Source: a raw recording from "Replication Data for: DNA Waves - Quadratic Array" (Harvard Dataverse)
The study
Cell-free polymer physics. Solutions of purified, stained DNA are driven by pressure through a square array of fixed micropillars and filmed by widefield fluorescence. DNA length, concentration, buffer and pressure vary between recordings. Nothing is alive or enzymatically active.

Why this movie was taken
It is one of a set with the same DNA solution at different pressures, here nominally 522 mbar; it was not chosen for what it shows and may be uneventful. Phage lambda DNA (48.5 kbp), 100 ng/µL in 5x TE with beta-mercaptoethanol (probably 3%). Grey is DNA-bound dye (YOYO-1), roughly following local DNA amount and illumination. The dark lattice is pillars, about 18 µm apart; channel walls are also dark. Single panel, 10x, about 1.6 µm per pixel (inferred), probably mid-array. 225 consecutive raw frames, 21 ms apart (19 ms exposure), from 27.62 to 32.33 s of a 60 s recording. When pressure was switched on or off, and the flow direction along the channel, are not recorded. Fluid can pass several pillars between frames, and single molecules are not resolved. Contrast is fixed within this movie, so brightness cannot be compared with others.

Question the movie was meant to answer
How is DNA fluorescence distributed among the pillars at this pressure, and does it change over time?

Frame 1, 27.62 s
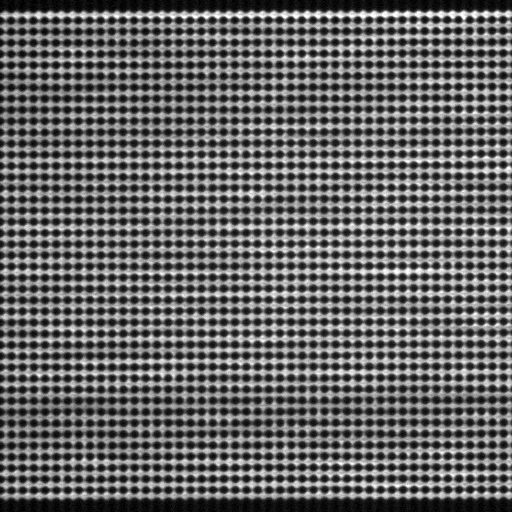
The system is a solution of long DNA coils pushed through a forest of fixed posts. Each lambda molecule is about 16 µm long if stretched, but at rest it coils to a micrometre or two. At 100 ng/µL, close to the overlap concentration implied for this DNA in similar work [PMC10893274], neighbouring coils probably touch or overlap, making the liquid viscoelastic. Flow squeezing between pillars shears and stretches the coils, and they recoil by thermal motion. If they reach the next pillar before relaxing, about 18 µm on, elastic tension can accumulate. In other polymer solutions this can destabilise flow without inertia. The experiment asks whether such stress redistributes DNA at this pressure.

Now DNA fills the whole array without large empty zones, but unevenly. It is brightest in open lanes parallel to the channel walls and dimmer in the gaps between successive pillars of a row. In a square lattice, optical blur alone should darken both kinds of gap similarly, and at 66 mbar in this array the two are much more alike, so the flow probably leaves less DNA in the sheltered gaps. Weak streaks spanning several pillars run along the lanes. In roughly the lowest quarter of the channel, fuller and emptier gaps alternate along the rows, with a crest about every five or six pillars, so the gap DNA is already patterned there. One frame cannot show flow direction, speed or whether this pattern moves.

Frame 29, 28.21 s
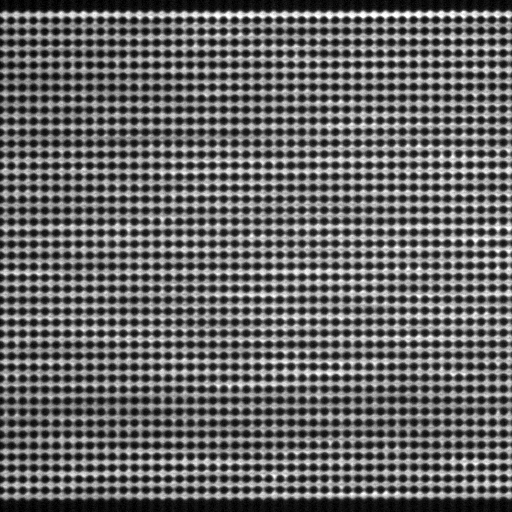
The DNA solution does two things at once: DNA-rich streaks race along the lanes, while slow waves of filling and emptying pass through the gaps between successive pillars. Over 0.6 s the streaks advance together toward the brighter end of the array, about five or six pillars per frame, or 4 to 5 mm/s. That gives the flow direction and explains why streaks vanish from any one place within a frame or two; diffusion over a micrometre or less could not do it.

In roughly the lowest quarter of the channel, and more weakly in a few rows below the upper wall, each gap gains and loses DNA about every 0.3 s. Crests lie about six pillars apart and step from gap to gap against the flow, at roughly 0.3 mm/s. The pattern moves upstream, not necessarily the DNA. In similar square arrays, DNA collects in and is shed from vortices in these gaps [PMC10893274], which could be the cycle here, though vortices are not resolved. Most rows around mid-channel show no clear wave.

Coils pass a pillar in about 4 ms, far faster than the 1.4 s relaxation time reported for lambda DNA [PMC10893274], so they probably stay stretched and can carry elastic stress between gaps.

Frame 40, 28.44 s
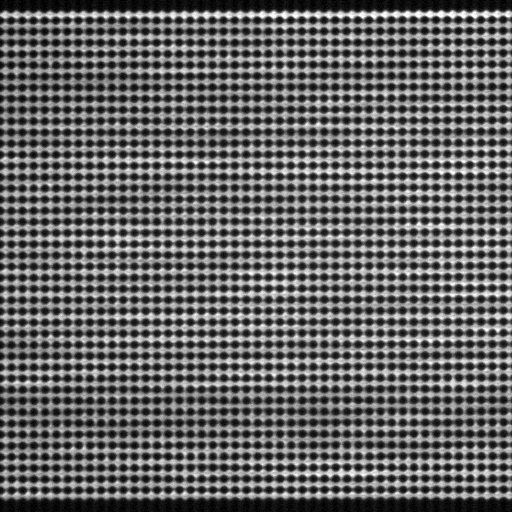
The DNA solution stays in a statistically steady state, with fast carriage in the lanes and slow waves in the gaps. Streaks keep advancing toward the brighter end at 4 to 5 mm/s, so nearly all the DNA in the lanes has been replaced over this 0.23 s. In the sheltered gaps nearer the lower wall, by contrast, the wave of filling and emptying carries on without interruption: crests about six pillars apart step upstream at roughly 0.3 mm/s. The wave outlasts the passage of lane fluid, so it is probably held by the gaps and their coupling rather than imported as a parcel.

The lower-half lane I singled out earlier now looks less special: bright streaks also appear in neighbouring lanes, and by now it is only modestly bright. The broad dim band nearer the lower wall persists through this turnover, so it is not one passing parcel. It lies at other heights in this field at some other pressures, which points to a lasting difference in DNA more than to illumination.

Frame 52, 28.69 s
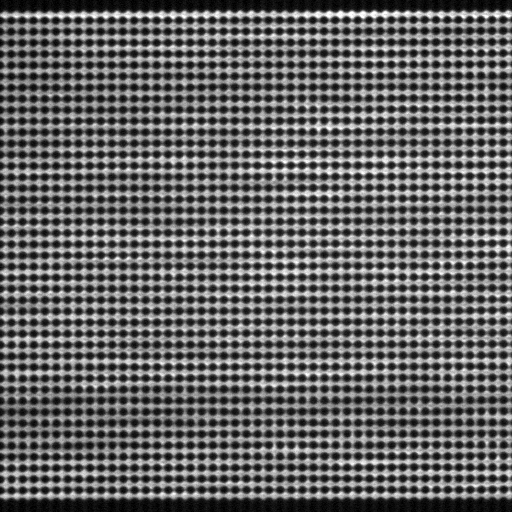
The DNA solution keeps both motions going over this 0.25 s: streaks run downstream along the lanes while gap waves climb upstream, most clearly in the rows nearer the lower wall. Thin DNA-rich streaks cross the array toward the brighter end at 4 to 5 mm/s, so a place in a lane keeps its streak only for a frame or two.

Most streaks are about one lane wide, five or six pillars long and ripple gently at the pillar spacing. DNA therefore probably follows streamlines that weave past the posts, with little visible crossing between lanes. Their length is close to the distance carried during one exposure, so the parcels themselves may be shorter.

The gap waves do reach sideways, though: near the lower wall, adjacent rows tend to fill at nearly the same time and place, so the gaps are loosely coupled across the lanes that separate them. Elastic stress in coils stretched along those lanes could link them, but stress is not visible here.

The lane against the upper wall stays bright and the broad dim band near the lower wall stays dim.

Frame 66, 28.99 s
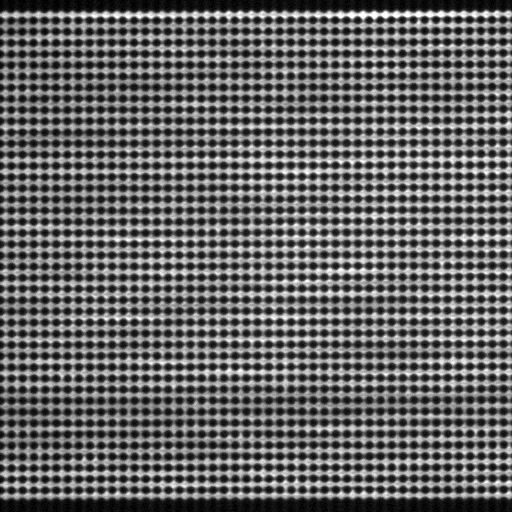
The DNA solution stays in its fluctuating steady state over this 0.30 s, and some lanes keep their excess DNA longer than one short streak should take to pass a given place. A few lanes below mid-channel, two neighbouring lanes carry bright stretches from about 28.84 s. One advances toward the brighter end at about five pillars per frame, close to the general flow; the other seems to move at roughly half that speed. A long DNA-rich thread, successive parcels or a slower streamline could explain the persistence. Coils tangled with their neighbours could be drawn into threads, but uneven mixing upstream could supply them too.

The gaps nearer the lower wall go on filling and emptying about every 0.3 s, with crests still moving upstream. They are a little less evenly spaced than before, so the rows keep the rhythm without marching in perfect order. The rows around mid-channel, where the lanes carry similar streaks, show no clear wave. Streaks alone therefore do not explain it.

The lane at the upper wall remains bright and the dim lower band is still present. The array stays slightly dimmer toward one end, as it does at every pressure, which probably reflects illumination.

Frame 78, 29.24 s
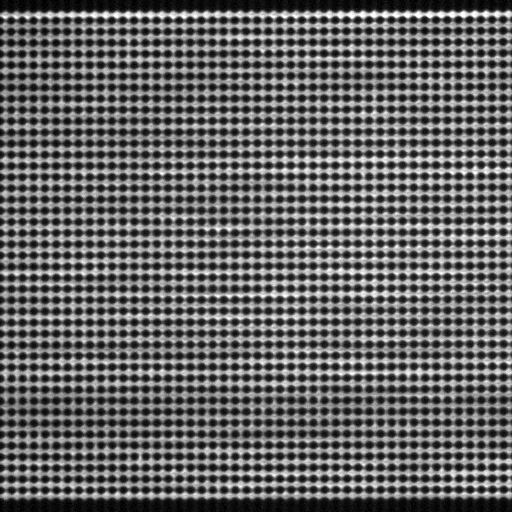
The DNA solution remains in its fluctuating steady state over this 0.25 s, with excess DNA passing from one set of lanes to another. The stretches a little below mid-channel that were bright until 28.99 s have lost their prominence, so that run lasted a few tenths of a second at most and was not a fixed feature.

In the lower half, just above the dim band, one lane carries bright stretches in most views from about 29.11 s to now. Lambda coils diffuse too slowly to cross a lane spacing in that time, so the switch probably reflects different parcels arriving from upstream, although a small sideways drift of one streamline cannot be excluded.

The gap waves continue near the lower wall, and a few rows below the upper wall now cycle more strongly, with adjacent rows tending to fill together. On both sides the crests move against the flow. DNA is thus probably being exchanged between lane and gap in step over several pillars, which fits an elastic coupling between neighbouring gaps better than independent random exchange. The bright upper-wall lane and dim lower band persist.

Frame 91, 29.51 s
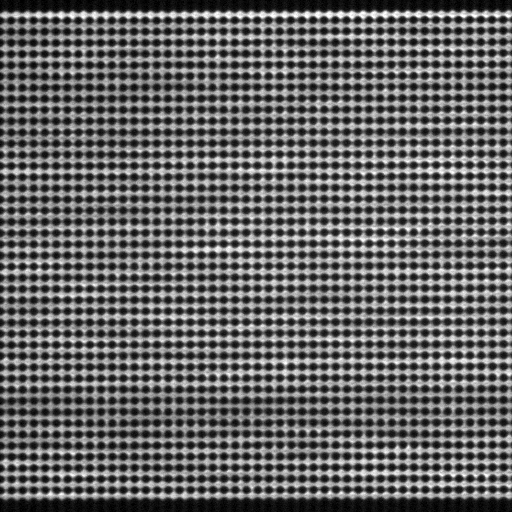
The DNA solution now shows its transport plainly in one parcel. In a lane just above the dim band, a bright stretch lies near the dimmer end at 29.34 s and reaches the far part of the array by 29.51 s, about 35 pillars on, or nearly 4 mm/s. It weakens and lengthens on the way, as would be expected if fluid moves faster at the lane centre than beside the pillars. The excess I noted in this neighbourhood from 29.11 s was therefore probably a supply of successive parcels from upstream.

The gaps between successive pillars stay dimmer than the lanes on average, but in the lower rows and a few rows below the upper wall they keep filling and emptying, and the cycle passes upstream from gap to gap. In the lower rows the gap brightness swings by roughly 40%, about twice the variation in mid-channel rows. DNA probably builds up in sheltered fluid and is then washed out, like the accumulation and shedding reported for gap vortices in square arrays [PMC10893274]. The bright upper-wall lane and dim lower band persist.

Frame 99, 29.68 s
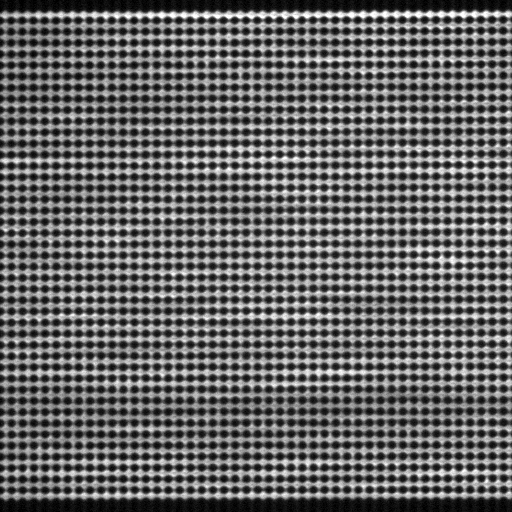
The DNA solution keeps its two motions over this 0.17 s, about the time lane fluid needs to cross the view. The mid-channel stretch seen at 29.51 s is gone. By now, short DNA-rich stretches lie in other lanes, including a compact patch about five pillars long just below mid-channel, toward the brighter end of the array.

That patch fits the general flow. A bright stretch lay about six pillars upstream in the same lane one frame earlier, close to 5 mm/s, and the 19 ms exposure would smear even a small clump over about that distance. The patch brightens parts of adjacent lanes, perhaps a tangled clump or neighbouring threads.

In the gaps, the wave of filling and emptying continues in the lower rows, with crests still about six pillars apart, and is also strong in the few rows below the upper wall. Its crests move upstream while the patch moves downstream, so the wave is not a train of such patches. The bright upper-wall lane and dim lower band persist.

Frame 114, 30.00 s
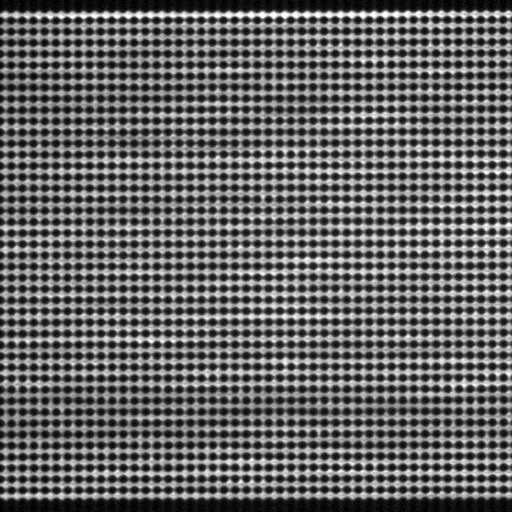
The DNA solution stays in its steady state over this 0.32 s, long enough for lane fluid to be replaced nearly twice, yet the gap waves run on. The compact patch seen at 29.68 s is gone within about 40 ms; at 4 to 5 mm/s it had only a few pillars left to travel, so it was probably carried out of the view.

By now, the patch's former lane holds a short DNA-rich stretch again, many pillars away, and a lane further down is bright over a stretch it also carried at 29.68 s. At this speed these must be new parcels. Favoured streamlines or chance could place them there.

In the lower rows, gaps keep filling and emptying while the crests move upstream. Their spacing is starting to shorten from about six pillars toward five, and their rhythm to slow slightly. The cycle is therefore not locked rigidly to the posts, and probably depends on how fast each gap collects DNA and how strongly neighbours are coupled.

DNA-poor streaks also travel along the lanes, so the fluctuations run both ways around the mean. The bright upper-wall lane and dim lower band persist.

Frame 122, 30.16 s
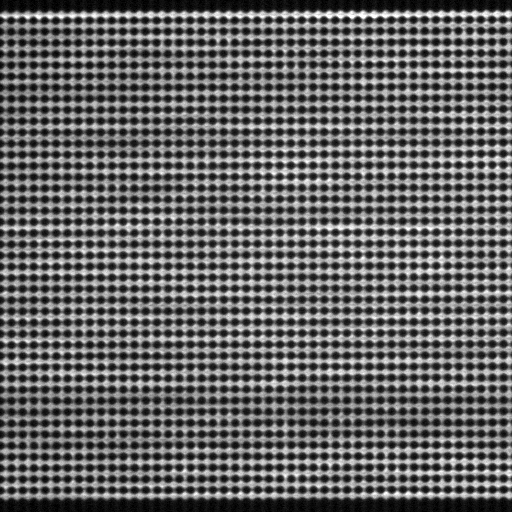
The DNA solution keeps its steady state, with lane parcels carried downstream and gap waves moving upstream. In a lane about a quarter of the way down from the upper wall, a short bright stretch appears near 30.08 s and seems to advance toward the brighter end by four or five pillars in one frame, then about twice that over the next two. That is roughly 4 mm/s, close to the average over all lanes.

At that speed, coils pass a pillar in about 4 to 5 ms and a few hundred pillars within the 1.4 s relaxation time reported for lambda DNA [PMC10893274]. Even if coils here relax somewhat faster, they have little time to recoil between posts, so tension can build up.

The gaps may show what that tension does. Near the lower wall, crests are now about five pillars apart and a little slower than at the start of the clip, and the rows closest to that wall swing more strongly. By 30.16 s, excess DNA also occupies a longer run just above mid-channel, probably another thread or train of parcels.

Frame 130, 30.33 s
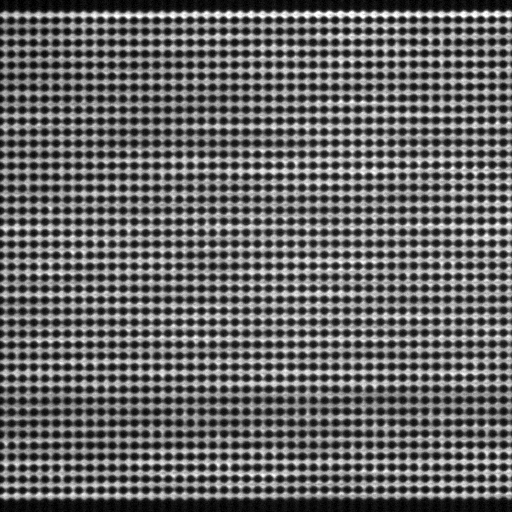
The DNA solution stays in its steady state over this 0.17 s, and the longer DNA-rich run just above mid-channel proves to be another temporary supply. It was about a dozen pillars long at 30.16 s, had weakened by 30.23 s and is not distinct at 30.33 s. At 4 to 5 mm/s toward the brighter end, its tail would need about 80 ms or less to leave the view, so simple carriage out of the field could account for the loss. Stretching into a fainter thread remains possible.

At that speed DNA crosses the whole visible array in about 0.2 s, so most molecules in the lanes are newcomers. They nevertheless reproduce the same pattern of bright lanes and dimmer gaps, and the same gap waves. Near the lower wall, and in the rows below the upper wall, crests keep stepping upstream while the fluid beside them is exchanged. The wave is therefore a property of the driven flow around the posts, probably sustained by stress passed from gap to gap, and not of particular molecules. The bright upper-wall lane and dim lower band persist.

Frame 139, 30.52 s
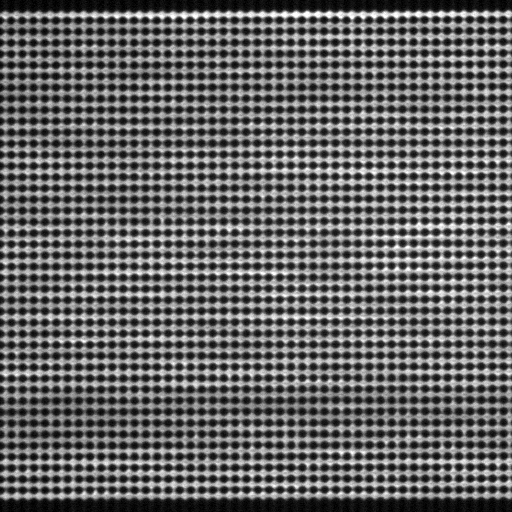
The DNA solution stays in its steady state, and one parcel shows the lane transport clearly. In a lane just above mid-channel, a bright stretch near mid-array at 30.46 s advances about six pillars by the next frame, then roughly ten more over the following two. In a higher lane, another stretch shifts about nine or ten pillars from 30.35 to 30.40 s. These steps give 4 to 5 mm/s, the same as the average over all lanes.

By 30.52 s, several lanes around that parcel carry excess DNA side by side, toward the brighter end. This loose cluster could be a DNA-rich region drawn out as it travels, unevenly mixed fluid from upstream or chance overlap. It lies in the quiet middle of the channel and belongs to fluid moving downstream, so it is different from the gap waves.

Those waves continue near the lower wall with crests about five pillars apart, moving upstream, and also below the upper wall. The channel is thus divided sideways into unstable and quiet rows, although the lanes are fed at similar speeds; small differences in DNA content or a wall effect could decide which rows oscillate. The dim lower band and bright upper-wall lane persist.

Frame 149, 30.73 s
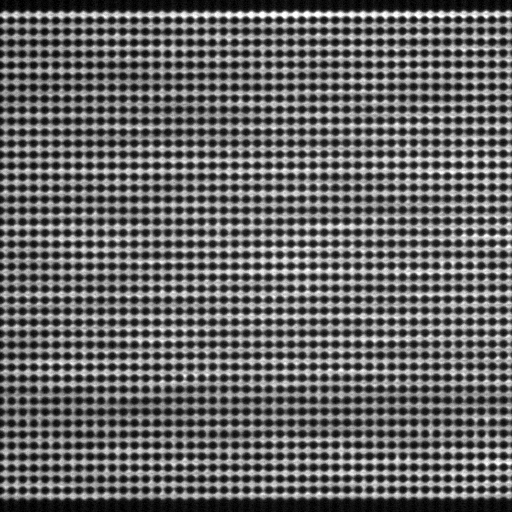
The DNA solution stays in its steady state over this 0.21 s, and the loose multi-lane cluster of 30.52 s proves short-lived. It is no longer distinct about 40 ms later. At 4 to 5 mm/s, most of it would have left the nearby brighter end of the array in that time, so simple carriage could explain the loss.

Between 30.67 and 30.69 s, bright stretches in a few lanes around mid-channel appear only two or three pillars further toward the brighter end. The average over all lanes still advances about six pillars per frame, so these are probably false pairings or a few slower streaks rather than a slowing of the flow.

The gap waves change more. Below the upper wall the filling and emptying weakens in this interval, while near the lower wall it is as strong as at any time so far, with crests about five pillars apart moving upstream. The unstable rows therefore wax and wane separately on the two sides of the channel, as loosely coupled oscillators might. By 30.73 s, DNA-rich streaks are scattered through other lanes. The bright upper-wall lane and dim lower band persist.

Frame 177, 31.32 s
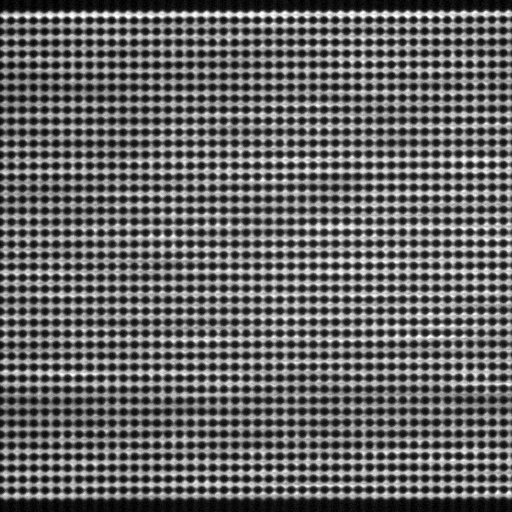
The DNA solution now shows its gap waves especially clearly. Over this 0.59 s, enough for lane fluid to be exchanged about three times, the gaps near the lower wall fill and empty about every third of a second. Crests line up across a few neighbouring rows into slanted bands about five pillars, or 90 µm, apart, lying further downstream toward the wall. The bands creep upstream at roughly 0.2 to 0.3 mm/s. The swing in these rows is about a fifth stronger than at the start of the clip.

Bands across the flow mean that gaps separated by a fast lane still act together. Larger concentration waves in square arrays of round pillars also run obliquely, in two mirrored orientations [PMC10603618]; here only a patch of rows takes part. An elastic instability is the likeliest cause, since inertia is negligible in comparable arrays, but the movie shows only DNA, not stress.

Meanwhile the lanes keep bringing DNA-rich and DNA-poor streaks. By 31.32 s, the lane just above the dim band carries a stretch about ten pillars long at the dimmer, upstream end, so it has probably only recently entered view. The bright upper-wall lane and dim lower band persist.

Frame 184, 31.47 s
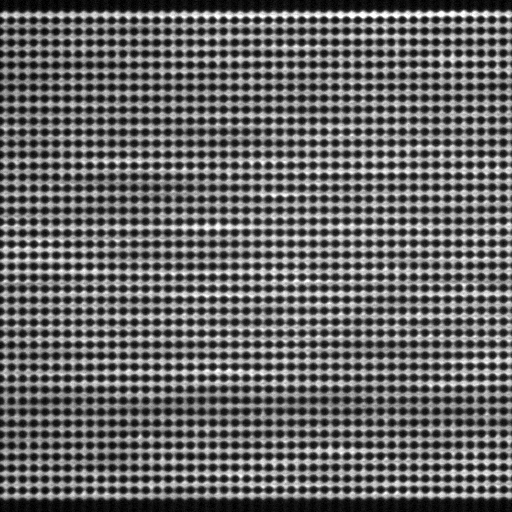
The DNA solution stays in its steady state, with DNA-rich and DNA-poor parcels carried alike toward the brighter end of the array. A bright stretch in the lower half advances about four pillars from 31.32 to 31.34 s. From 31.45 to 31.47 s another, just above mid-channel, moves a similar distance, as does a dim patch a few lanes above it. These give between 3 and 4 mm/s, slightly below the average over all lanes.

Deficits and excesses moving alike suggest that the lane streaks are uneven DNA carried by the fluid. Some dim patches span a few lanes. Uneven mixing upstream, or DNA held back and released by the gaps, could produce them.

The gap fluctuations are different: near the lower wall, their slanted crests, about five pillars apart, keep moving upstream, against these parcels. Simple carriage by the lane flow could not do that, so they are probably passed from gap to gap.

The lane above the dim band brightens again mid-array, probably with a later parcel than that of 31.32 s.

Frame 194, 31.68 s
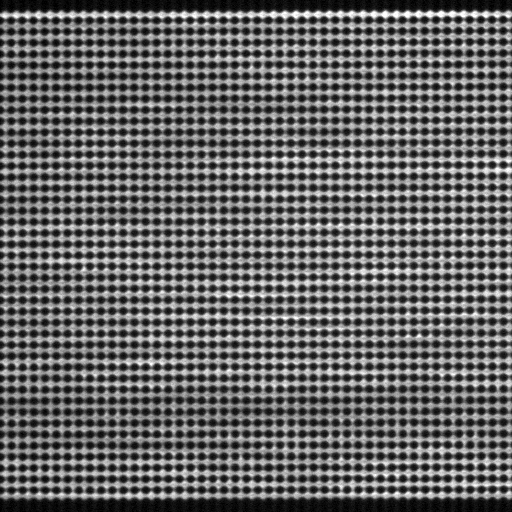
The DNA solution stays in its steady state, and one DNA-rich parcel seems to spread as it travels. In the lane just above the dim lower band, the bright stretch of 31.47 s advances about ten pillars toward the brighter end by 31.53 s, or nearly 3 mm/s, slower than most streaks. Meanwhile it lengthens, and the next lane toward the lower wall carries a bright stretch alongside it that continues to about 31.57 s, when the first is no longer distinct. Faster flow at lane centres than beside pillars could draw the parcel out, and exchange across the row of pillars could pass some DNA to the neighbouring streamline.

Such exchange is plausible here because this lane borders the unstable rows, where gaps fill and empty about every third of a second. Their crests, about five pillars apart and slanted across a few rows, still creep upstream.

Two more stretches, near mid-channel, appear to shift six and eleven pillars from 31.64 to 31.68 s, while another barely moves between 31.62 and 31.64 s, so speeds vary or some pairings are wrong. The dim patches of 31.47 s are gone. The bright upper-wall lane and dim lower band persist.

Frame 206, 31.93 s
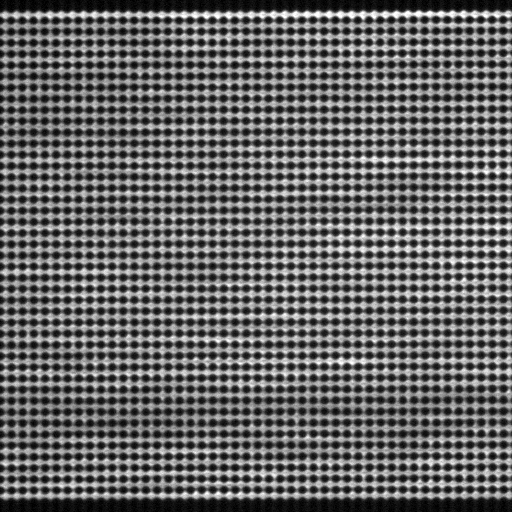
The DNA solution stays in its steady state, but one lane, a few lanes above the dim lower band, keeps carrying excess DNA in most views from 31.68 to 31.93 s. At 4 to 5 mm/s, the fluid in view is more than replaced in that time, so a train of parcels or a long uneven thread on one streamline is likelier than a single clump. A lasting upstream source or chance succession could both supply it.

Within that lane, a bright stretch seems to advance about nine or ten pillars toward the brighter end from 31.85 to 31.89 s, then about ten more by 31.93 s, or roughly 4 mm/s. Several stretches share the lane, so this pairing is uncertain, but it agrees with the general flow. By 31.93 s the stretch is only about four pillars long, close to what exposure smear alone would give at that speed.

Nearer the lower wall, slanted crests of gap DNA about five pillars apart continue to move upstream, while the rows below the upper wall cycle more weakly. The slow wave is therefore now strongest on one side of the channel.

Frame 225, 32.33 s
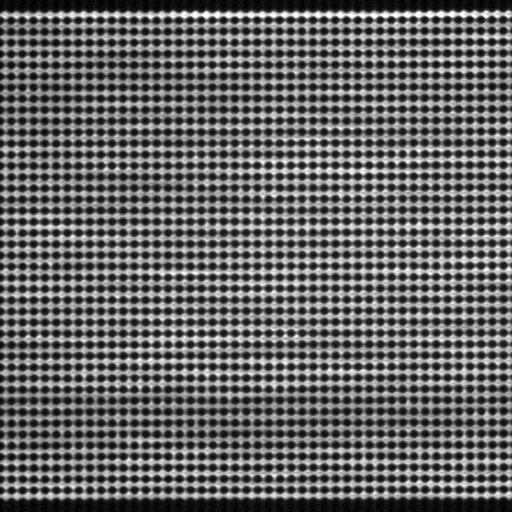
The DNA solution ends the recording in the same driven steady state. At 4 to 5 mm/s, the lane fluid in view was exchanged about twice in this 0.40 s, and some 25 times since 27.62 s, yet incoming molecules keep rebuilding the same bright lanes, dimmer gaps and gap waves.

The lane with a bright core at 31.93 s is less distinct now, so its supply was temporary too. Strong DNA-rich stretches appear at the dimmer, upstream end in two lower-half lanes, at 32.20 and then 32.27 s. The later one can be followed frame by frame toward the brighter end, some 14 pillars by 32.33 s, or about 4 mm/s.

Near the lower wall, gaps are still filling and emptying about three times a second, with crests five pillars apart moving upstream. They kept this up throughout the 4.7 s, slowing by roughly a quarter as the crests drew closer together; the weaker waves below the upper wall have faded somewhat. An elastic instability of gap fluid probably drives them, but stress and vortices are not seen directly. The dim lower band and bright upper-wall lane persist.

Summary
Pressure drives long lambda DNA coils, near their overlap concentration, through the posts. From 27.62 to 32.33 s the solution held a steady state made of two motions. In the lanes, DNA-rich and DNA-poor streaks, mostly one lane wide, were carried toward the brighter end of the array at 4 to 5 mm/s, replacing the lane fluid in view some 25 times. Their usual length, five or six pillars, is close to the exposure smear, so the parcels may be shorter. Some lanes carried excess DNA for a few tenths of a second.

In the gaps between successive pillars, DNA accumulated and was lost about three times a second in roughly the lowest quarter of the channel, and more weakly in a few rows below the upper wall. Crests lay five to six pillars apart (about 90 to 110 µm) and stepped upstream from gap to gap at roughly 0.2 to 0.4 mm/s. Near the lower wall they spanned several rows as slanted bands, clearest from about 30.8 to 31.3 s. Over the clip the spacing shrank from about six pillars to five and the period grew from about 0.28 to 0.34 s. Most mid-channel rows showed no clear wave.

Coils pass a post in about 4 ms, against a relaxation time of 1.4 s reported for lambda DNA [PMC10893274], so they probably stay stretched. Stress, vortices and single molecules cannot be seen.

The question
At this pressure DNA is spread through the whole array, with brighter lanes and dimmer gaps between successive pillars. This average persists, but the distribution does change over time: streaks run downstream in the lanes, and regular waves of gap filling and emptying run upstream in part of the channel. No lasting empty zones formed.

The movie answers clearly that slow, regular gap waves are present, confined to some rows, and only modestly changing over 4.7 s. In the same array, gaps show no such waves at 66 or 222 mbar, similar waves in part of the channel at 422 mbar and in most rows at 622 mbar, so this pressure probably lies just above their onset. It answers only partly why: exposure smear hides fast structure, and the onset of flow lies outside the clip.

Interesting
1. The gap waves move against the flow, more than ten times slower than the lane fluid. In similar square arrays, DNA collects in gap vortices and is shed [PMC10893274]; coupling between such gaps through stretched coils could pass the cycle upstream. I am confident of the waves and their direction, and only moderately sure of an elastic cause. High-magnification imaging of single gaps, with polarisation to report DNA stretching, would test it.

2. Waves occupy rows near the lower wall and below the upper wall but not most of the middle, although lane speeds are similar. Small differences in DNA content, pillar shape or wall effects could decide this. Repeating the run, reversing the flow and stepping the pressure finely would show whether the active rows are fixed.

3. Gaps between successive pillars are dimmer than lanes. Gaps are about 0.6 times as bright as the narrow parts of the lanes here, but above 0.8 times at 66 mbar, so flow probably depletes them. DNA-poor dead zones are known from similar arrays [PMC10603618]. Imaging at rest and with a small dye would confirm it.

4. The dim lower band lies at other heights in this field at other pressures, so it probably reflects DNA rather than illumination; the bright upper-wall lane is present at all pressures and may be geometric.

